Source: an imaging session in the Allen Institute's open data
# Motor cortex when the spout comes anyway

A thirsty mouse was supposed to earn water by making one neuron in its motor cortex fire. By the task's own score it was almost perfect: the neuron brought the water spout to the mouth on 143 of 144 trials. Yet on 24 of those trials the mouse left the spout hanging there and did not drink.

The neuron's resting glow was nearly enough to move the spout unaided, so the spout kept coming after the mouse had begun to lose interest. That accident shows the same 28 cells meeting the same tone and the same approaching spout in an eager animal and then in a half-hearted one. The cells went on registering the start of each trial. But the shared surges of activity that had punctuated the wait for water grew scarce, and came only once the spout was near. One cell also lost most of its response to licking, although the mouse still licked.

## The circuit and the task

The cells lay 150 micrometres below the surface of primary motor cortex, in upper layer 2/3. This layer combines input from sensory cortex, frontal cortex and thalamus, and excites the deeper neurons that command the brainstem and spinal cord. A two-photon microscope measured each cell's fluorescence, an indirect sign of firing, 58 times a second. Activity is given here as a percentage above a cell's resting brightness.

The mouse was a 13-week-old male. It carried the gene-editing enzyme Cas9, but the records name no edited gene, no indicator, no cell type and no training history. It was imaged for under two minutes at rest and then for 27 minutes in the task.

Each trial began with a short tone and the spout 7 millimetres from its drinking position. Whenever one chosen cell, the conditioned neuron, was brighter than a trigger level, the spout advanced, faster for greater brightness. It had ten seconds to arrive, and the mouse then had two seconds to lick for water. After a three-second pause, the neuron had to fall briefly quiet before the spout withdrew for the next trial. The other 27 cells, called neighbours here, had no control over the spout. In published work with this kind of task, mice raise the conditioned neuron's activity within tens of trials while most surrounding cells change little (Daie and colleagues, bioRxiv, 2026).

This session divides at the first failure, 13 minutes in. In the first half, 73 trials, the mouse drank every time. In the second half it drank 46 times and refused 24 times, and once the spout ran out of time. Even its drinking grew less keen. Licks that met the spout before it had fully arrived fell from 81% of drinks to 43%, and the typical drink shortened from 0.75 to 0.54 seconds. Fading thirst is the likely cause, though fatigue or drowsiness would look similar.

## A resting neuron did most of the work

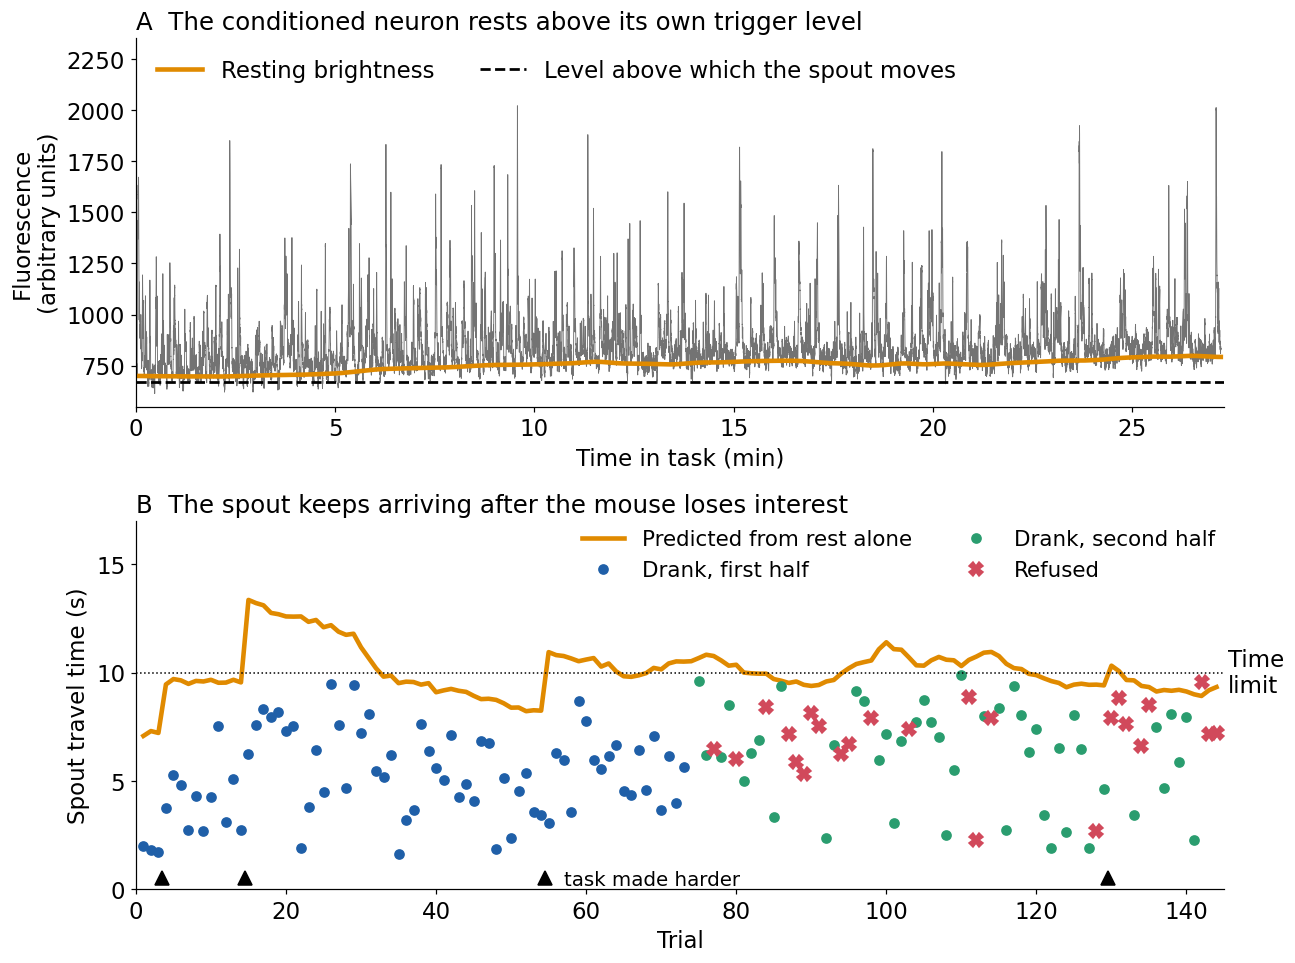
The conditioned neuron rested slightly above its trigger level from the start, and its resting brightness then climbed by 14%. The climb was not special to it. Of the 28 cells, 27 brightened, by a median of 11%, which points to a slow change in the optics or the tissue.

Resting brightness and measurement noise supplied about 60% of the spout's travel on a typical trial, and 76% on refused trials. With no bursts at all, the neuron would have delivered the spout in about ten seconds, right at the deadline. Its real activity cut that to a median of 6.2 seconds. On 65 of the 143 arrivals it never rose even 50% above rest.

The task was made harder four times, reducing the neuron's leverage 2.7-fold overall, and the brightening partly cancelled those steps. The neuron's spontaneous activity from before the task, added to this rising glow, would have met the deadline 98% of the time. The mouse could therefore get its water almost as surely by waiting. That probably left little pressure to learn.

## The conditioned neuron moved with the crowd

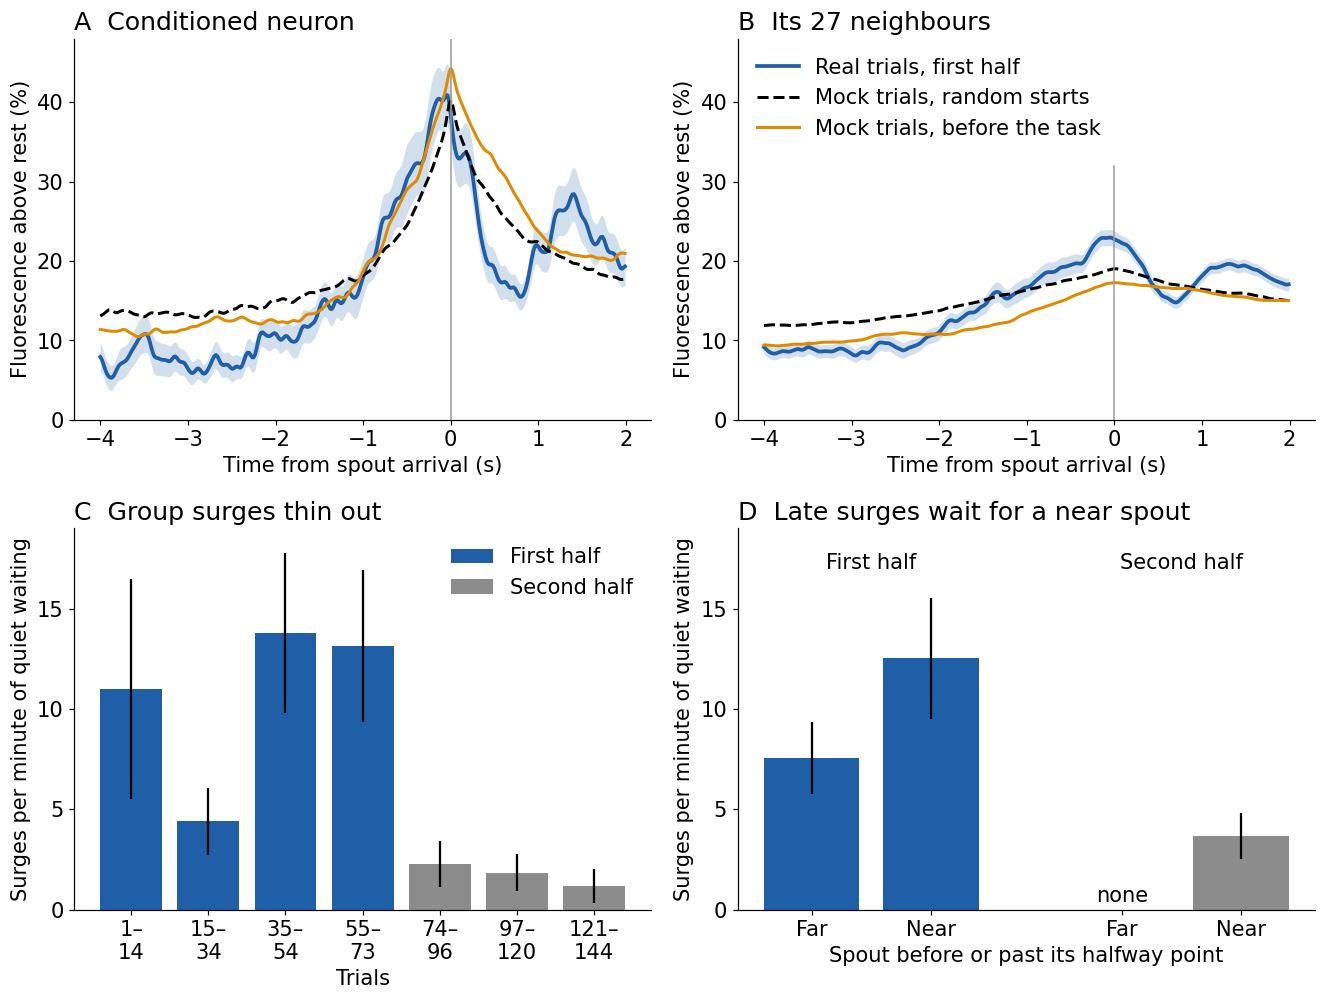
In the first half, the conditioned neuron rose from 7% above rest a few seconds before arrival to 30% in the final second. This was the largest rise of any cell, and it looks like a learned command.

Most of it follows from the rules of the task. A burst makes the spout rush forward, so arrivals tend to land on bursts, whatever caused them. Mock trials show the size of this effect: they apply the same rule to the same neuron's activity from arbitrary starting moments. They gave 26% in the final second, only a little below the real value (p = 0.04). Mock trials drawn from the rest period, before the task had begun, gave 28%. The rules also largely explain why the neuron was brighter between trials than during them, 19% against 10%, since trials tended to end on bursts and had to begin in lulls.

The neighbours rose too, from 8% to 19%, against 17% in mock trials (p = 0.006). Mock trials reproduce about half of that rise, because these cells tend to be active together. One shared fluctuation accounted for 36% of the variation across the group, and the typical pair of cells had a correlation of 0.31. The conditioned neuron ranked eleventh of 28 in how closely it followed the rest.

One stretch does suggest learning. During 40 trials at a fixed difficulty, travel time fell from 7.3 seconds in the first twenty to 4.7 in the second twenty. Rising resting brightness explains about a third of the added speed, and activity above rest explains the remainder. In the final second the conditioned neuron gained more than any other cell, though several neighbours came close. Its gain was statistically uncertain (p = 0.13), and it showed no upward trend across the first half as a whole.

The simplest reading is that the mouse reached this neuron through an input common to the whole patch, perhaps by moving or by becoming alert. Movement signals are known to be widespread in the mouse brain and strongest in its motor regions (Wang and colleagues, Nature Neuroscience, 2025). No record of body movement was available here, so that link is a guess.

## Shared surges thinned out as interest faded

Between the tone response and the first lick, the neighbours sometimes rose together from a quiet state to more than 20% above rest. In the first half, sustained surges of this kind began 9.6 times per minute of quiet waiting. In the second half they began 1.7 times per minute, a five- to sixfold drop, or threefold if brief surges are counted too. The late rate resembles that of the rest period before the task, about three per minute, although that figure rests on only four surges. The eager mouse's rate was itself uneven (panel C above). It sank to about 4 per minute on trials 15 to 34, just after the task was made harder, and tripled over the next twenty trials, the stretch in which the spout sped up.

The surges themselves had not become weaker. Counted at all times, including around drinks, they became only about 40% less frequent, and they peaked at 29% above rest in the first half and 31% in the second. The neighbours' average activity slipped only from 13% to 12%, and the same pairs of cells stayed partners: the pattern of pairwise correlations matched between halves at 0.86.

Surges favoured the later part of the wait. In the first half they began more than twice as often once three seconds had passed since the tone (p = 0.03), but many came while the spout was still far away. In the second half, every sustained surge began with the spout already past halfway (panel D). Counting brief ones too, 19 of 21 did, although the spout was that close for only half of the quiet waiting time (p < 0.001). Mock trials showed no such preference. Most of these surges were followed by a lick within about a second, so they may mark the mouse noticing the spout and getting ready to drink.

What changed, then, was when and how often the network was set going, with little effect on how strongly it responded. That would fit a change in an outside drive, from frontal cortex, thalamus or the arousal systems, acting on stable local wiring. Fading motivation is a plausible cause. Other work shows that mice switch between engaged and disengaged states lasting minutes, and that pupil size and spontaneous movement track those states (Hulsey and colleagues, Cell Reports, 2024).

## Trial onset got through, but a refused spout hardly did

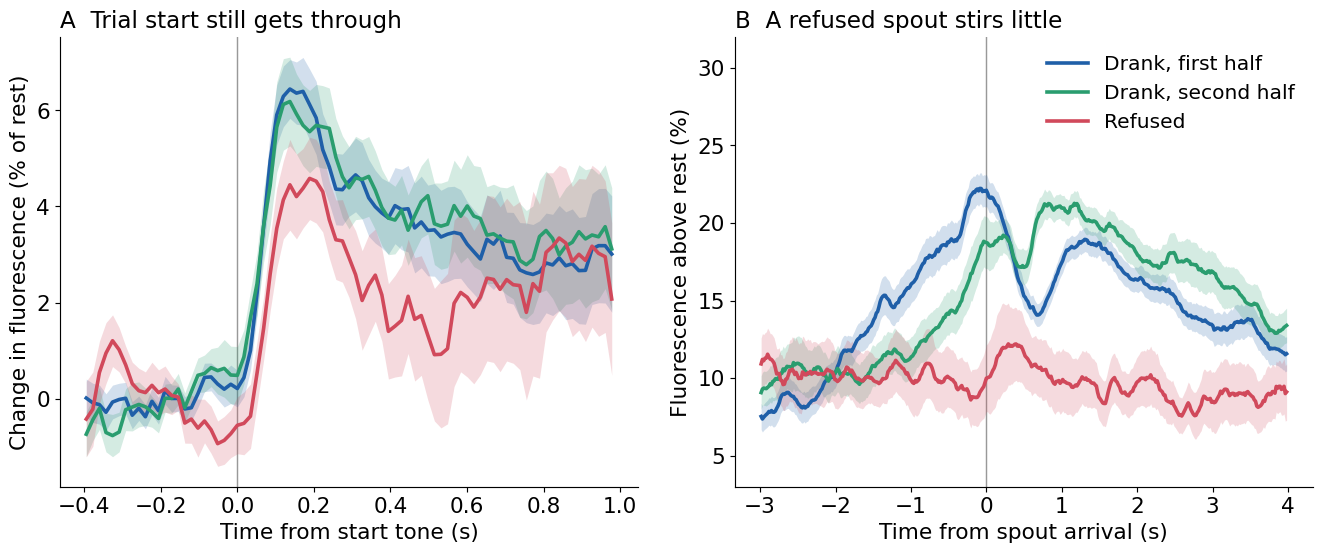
The start of a trial excited 21 of the 28 cells. The neighbours' fluorescence began rising about 50 milliseconds after the tone and peaked near 130 milliseconds. The spout starts forward at the same moment, but its much faster withdrawal just beforehand drew no group response, so the tone is the likelier cause.

This quick response did not wear out. It averaged 4.8% of resting brightness in the first half, and 4.8% again on second-half trials that ended in a drink. It was still present on 21 of the 24 refused trials. There it averaged 3.0%, which may be a real reduction but was not a reliable one (p = 0.11).

The spout's arrival was different. In the two seconds after it, the neighbours stood 20% above rest on second-half trials with a drink and 10% on refused trials. Twenty of the 28 cells were reliably more active when the mouse drank. A refused arrival lifted the group by less than two percentage points, and no single cell responded reliably. Yet the spout had covered the same distance to the same place in a similar time, 7.3 seconds against 6.6.

The cells gave little early warning of a refusal. Their activity just before the tone carried at most a marginal hint, and their activity in the next two seconds carried none. The two kinds of trial parted in the last second of the approach. Even where the tongue had not yet touched the spout, the neighbours then stood at 14% before a drink and 9% before a refusal (p = 0.02).

The patch therefore seems to receive two kinds of drive. A fast one, possibly an alerting or small startle response, arrives largely regardless of appetite. A larger, slower one builds just before the mouse acts on the spout and outlasts the drink. Refused trials lacked both the licking and the water, so they cannot tell those two apart.

## Drinking briefly quieted most cells

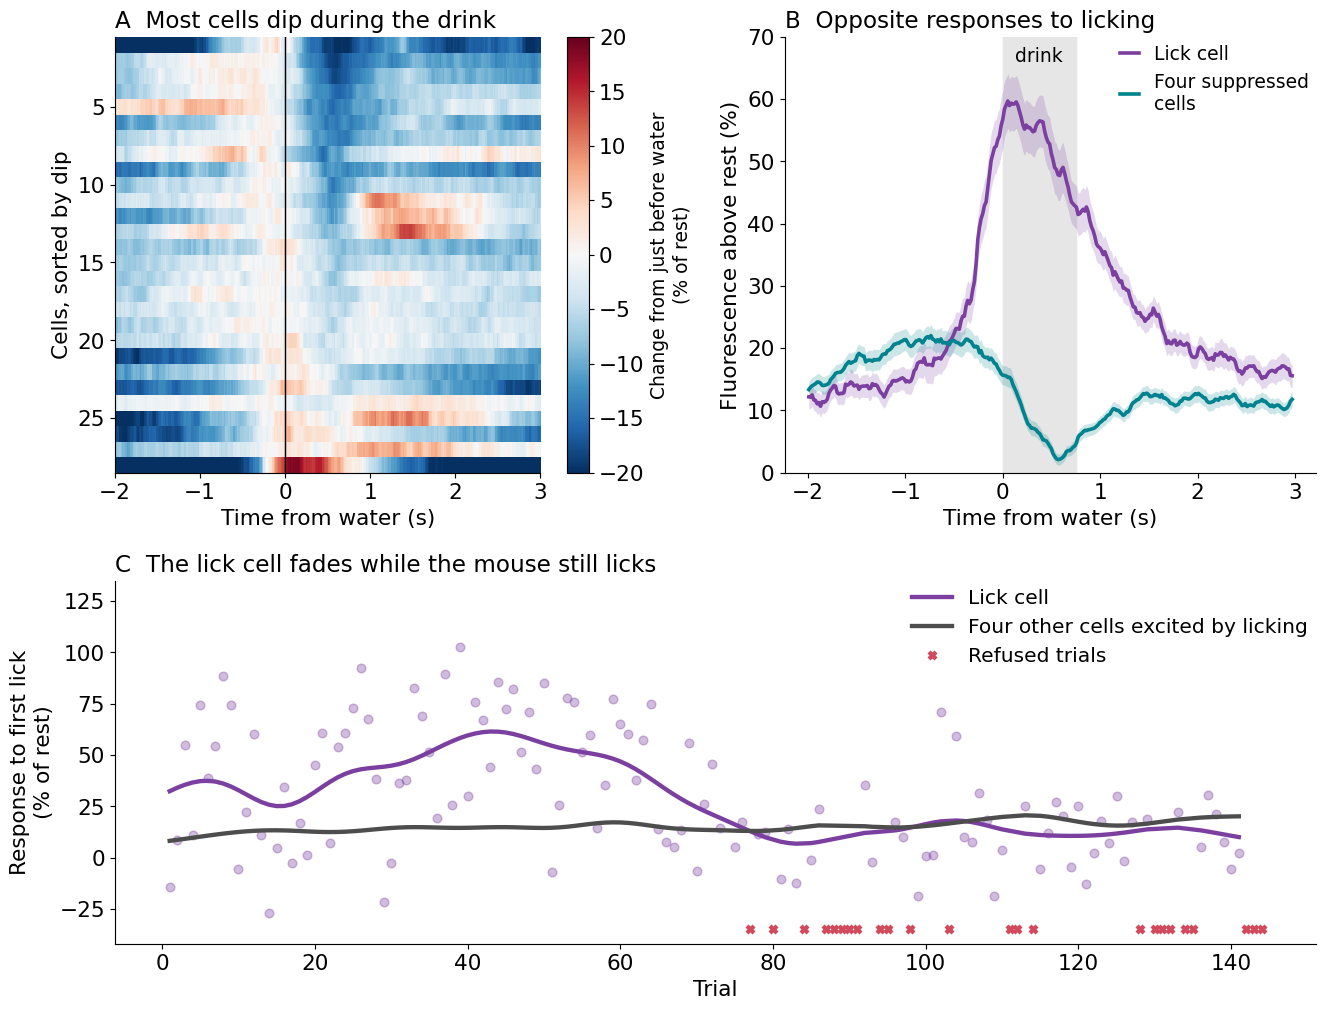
Motor cortex might be expected to stay busy while the tongue is working. In the eager mouse, the group instead peaked around the first lick and then fell away. About half a second after water appeared, 22 of the 28 cells had dimmed, on average from 19% above rest to 10%, roughly their level early in the wait. Some decline is expected after any burst, but in 13 cells the drop clearly exceeded that following mock arrivals. After the last lick, 17 cells rose again, leaving a notch in the group's activity roughly as long as the drink.

Four cells were suppressed outright. They fell from 19% to 4%, well below the 10% they held in the lull before the tone. In the second half, with shorter drinks and less activity to interrupt, the dip was briefer and shallower. Half a second after the water only five cells were reliably down, and they included the same four.

The fall may not need water. In bouts of licking without a fresh drop, the neighbours also peaked as licking began and then declined, from 24% to 21%, against 22% to 16% at the same stage of a real drink. Those bouts were shorter, which could account for the difference. Brain movement is an unlikely explanation. The focus, estimated coarsely once a second, shifted by one to two micrometres, and did so equally before the water, when the cells were bright, and during the drink, when they were dim.

A plausible mechanism is that the mouse holds the rest of its body still while it drinks, withdrawing the drive behind the surges. Local inhibition recruited by licking could deepen the pause in a few cells. Brief suppression of sensorimotor cortex is known to help mice withhold a movement in another task (Esmaeili and colleagues, Neuron, 2021), but inhibition was not measured here.

## One lick cell faded before the refusals began

One cell ran strongly against the dip. It stayed nearly flat during the approach, then shot up as the tongue first touched the spout, peaking about a third of a second later. In the first half this jump averaged 42% of its resting brightness, more than twice that of any other cell.

In the second half the jump averaged 12%, on trials where the mouse did lick and did get water. Jumps above 50% occurred on 35 of 73 early drinks and on 2 of 46 late ones. The response had first grown, from 33% over the first 30 trials to 58% over the next 30. Its decline was under way before the first refusal, on trial 77: it averaged 34% on trials 61 to 76, and 12% from then on.

Fewer licks do not account for this. Among drinks of five or six licks, the response still fell from 34% to 13%. Nor had the cell been lost from view, since it stayed bright and occasionally gave a large response. Four other cells excited by licking held their responses, at 14% early and 17% late.

This cell may carry something that accompanies eager licking, such as the force or reach of the tongue, a brace of the paw, or the worth of the water. One observation goes against a pure thirst signal: the response was also weak, at 17%, on trials 11 to 20, when the mouse should have been very thirsty. It is also a single cell, noticed because it changed the most.

## Large events were rare, and mostly shared

The typical cell produced 3.5 large events per minute, counting distinct peaks more than 50% above rest. Rates ranged from 1.5 to 8.4, with the conditioned neuron second highest at 7.8. A typical event lasted just over half a second at half its height, and the typical cell spent only about 2% of its time at such levels. Two thirds of all events fell within the fifth of the time when the other cells were most active.

The cells spanned a range of styles. Eleven were mostly flat, with sharp events about 0.4 seconds wide. Eight at the other extreme swelled and subsided almost continuously, with events about 0.9 seconds wide. These may be cells that fire steadily, as many inhibitory neurons do, or cells whose signal includes more light from surrounding fibres.

The timing of tones, arrivals and water predicted only 6 to 8% of a typical cell's moment-to-moment variation. For one cell it predicted less than 1% in both halves. That cell fired just 43 large events, among them the largest in the recording, which more than tripled its brightness. They followed the tone no more often than chance. Whatever drove this cell so hard, perhaps a particular posture or movement, was not something the task asked for.

## How far this reaches

These are 28 hand-picked cells in one mouse on one day. The choice probably favoured active cells, so the layer as a whole is likely to be sparser. Each signal also includes light from nearby axons and dendrites, which inflates shared activity and could account for small responses seen in nearly every cell. It cannot easily explain neighbours moving in opposite directions during a drink, or one cell fading while others hold steady. Finally, lost interest and elapsed time went together. Giving the mouse water early in another session would test whether thirst is what sets the rate of the surges.

